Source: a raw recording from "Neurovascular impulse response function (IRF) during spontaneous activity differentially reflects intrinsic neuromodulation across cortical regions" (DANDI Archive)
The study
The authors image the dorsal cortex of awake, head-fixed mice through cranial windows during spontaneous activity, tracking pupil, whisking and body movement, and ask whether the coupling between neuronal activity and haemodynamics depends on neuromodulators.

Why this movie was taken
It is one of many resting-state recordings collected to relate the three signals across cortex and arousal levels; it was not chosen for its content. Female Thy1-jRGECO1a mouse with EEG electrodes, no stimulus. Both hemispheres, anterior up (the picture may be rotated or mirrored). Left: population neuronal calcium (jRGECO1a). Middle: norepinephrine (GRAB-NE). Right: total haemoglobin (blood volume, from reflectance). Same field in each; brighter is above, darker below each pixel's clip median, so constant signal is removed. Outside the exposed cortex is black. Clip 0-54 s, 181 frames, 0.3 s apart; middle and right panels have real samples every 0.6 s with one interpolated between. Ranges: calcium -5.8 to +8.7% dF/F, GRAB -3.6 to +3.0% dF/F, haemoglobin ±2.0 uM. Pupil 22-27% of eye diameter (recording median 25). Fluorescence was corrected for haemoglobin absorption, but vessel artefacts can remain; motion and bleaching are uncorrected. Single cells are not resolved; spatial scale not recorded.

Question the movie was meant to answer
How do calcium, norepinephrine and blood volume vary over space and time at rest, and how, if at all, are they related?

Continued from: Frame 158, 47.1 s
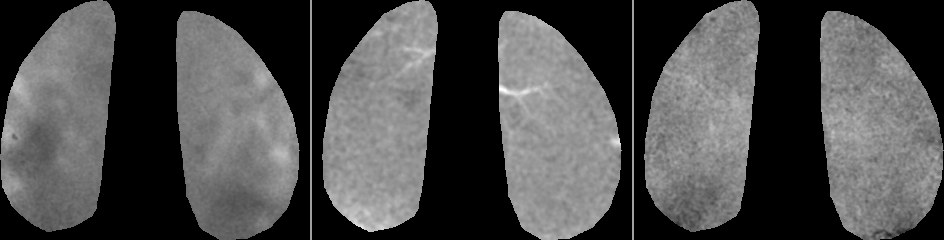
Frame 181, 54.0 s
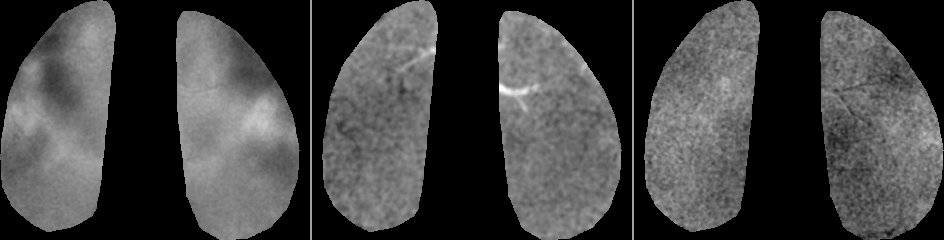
Excitatory populations end the clip still alternating between lateral bursts and quiet. A strong paired lateral burst peaks at 48.0 s, fades unequally at 48.3 s and gives way by 48.9 s to low calcium almost everywhere. At 49.5 s one hemisphere is mostly quiet while central and lateral patches persist in the other. Lateral cortex falls silent at 50.1-50.4 s, anterolateral cortex fires on both sides at 50.7-51.0 s, and central-to-posterolateral bands follow by 52.8 s. Lateral cortex fires again on both sides at 53.4 s and is fading by 54.0 s.

Blood volume drops from a peak at 47.4 s to a deep trough at 48.6 s, so no broad hyperaemia follows the burst, though lateral cortex stays about 0.3 uM above the rest. It peaks again at 51.0 s, falls by 52.2 s, and by 54.0 s is locally raised in lateral cortex of both hemispheres, 0.6 s after the 53.4 s burst. Local coupling therefore rides on a larger global vasomotor swing.

GRAB-NE reaches its highest level of the clip at 48.6 s, across both hemispheres, as blood volume troughs and calcium falls. That is what a norepinephrine pulse with vasoconstriction might look like, but it lasts one sample, so a shared optical change or movement is equally possible. Over the whole clip the midline pial tree has slowly lost haemoglobin, from about 0.4 uM above its surroundings to 0.25 uM below, while GRAB-NE along it has risen, so the vessel reversals sit on a slow drift, probably vessel narrowing with incomplete correction.

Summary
In this awake mouse, excitatory populations fire in brief, regional, often bilateral bouts on a cortex whose blood volume and GRAB-NE signal swing more broadly. Lateral foci, probably somatosensory, burst in both hemispheres at 3.0, 10.8, 14.4, 32.4, 44.1 and 48.0 s; anterolateral cortex bursts on both sides at 9.6, 24.9, 27.9 and 38.7 s. The two territories sometimes alternate and sometimes fire together (10.8, 14.4 s). Bursts collapse within about 0.3-0.6 s, sometimes into widespread quiet (11.7, 31.2, 48.9 s), probably through lost shared drive or recruited inhibition.

Blood volume rises and drains across both hemispheres every second or two, most strongly in the anterior surge at 28.8 s, the filling of a pial tree at 37.2 s and the troughs at 39.0 and 48.6 s. Beneath these swings, active regions gain haemoglobin within about a second. Midline pial vessels slowly lose haemoglobin over the clip.

GRAB-NE shows no calcium-like foci. It often opposes haemoglobin, lowest at 28.8 s and highest at 48.6 s.

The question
The movie answers partly. Calcium is regional and changes within 0.3 s, haemoglobin is broad with vessel detail, and GRAB-NE is mostly diffuse. Once the cortex-wide average is removed, local haemoglobin follows local calcium by about 0.9 s (mean r 0.37; no more than 0.06 when time-shifted), and a similar lag appears in another recording of this mouse and in another mouse. The cortex-wide averages show no such lag, so strong bursts such as 14.4 s can lack visible hyperaemia. GRAB-NE and haemoglobin oppose each other at zero lag (r -0.53) with no consistent lead, compatible with norepinephrine-related constriction but not proof of it: the sample-to-sample reversals are almost matched by a mutant sensor that cannot bind norepinephrine, although that control moves with haemoglobin rather than against it. No consistent calcium-GRAB-NE relation was found beyond a weak local mirror of the haemoglobin response. The pupil stays narrow, so larger arousal changes are untested; in another mouse, GRAB-NE rises several per cent as the pupil dilates.

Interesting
First, behaviour may pace the slower signals. In two-second averages, blood volume rises with whisking (r 0.66) and GRAB-NE rises one bin later (r 0.79, little changed after allowing for haemoglobin), as a small norepinephrine pulse might. Two other recordings agree, but the mutant sensor also follows whisking (r 0.60), so part must be optical or movement-related. Confidence in the timing is fair, in the cause low. Faster whisking traces with the mutant sensor in the same mice would test it.

Second, lateral cortex is less tightly paired across hemispheres than anterolateral cortex (r 0.61 against 0.89), and one side can lead or burst alone (30.0, 34.2, 36.0 s). Alternation between the two territories is weak overall. State-dependent callosal recruitment or unequal thalamic or whisker input could explain the asymmetry; faster imaging with callosal silencing would help.

Third, distal pial branches became haemoglobin-rich at 36.0-36.6 s, before the whole tree at 37.2 s, after nearby firing. This resembles the retrograde dilation known from whisker stimulation (PMC7481125), though venous drainage is not excluded. Confidence is low: it is one event, sampled every 0.6 s. Two-photon diameter measurements with endothelial conduction disrupted could test it.

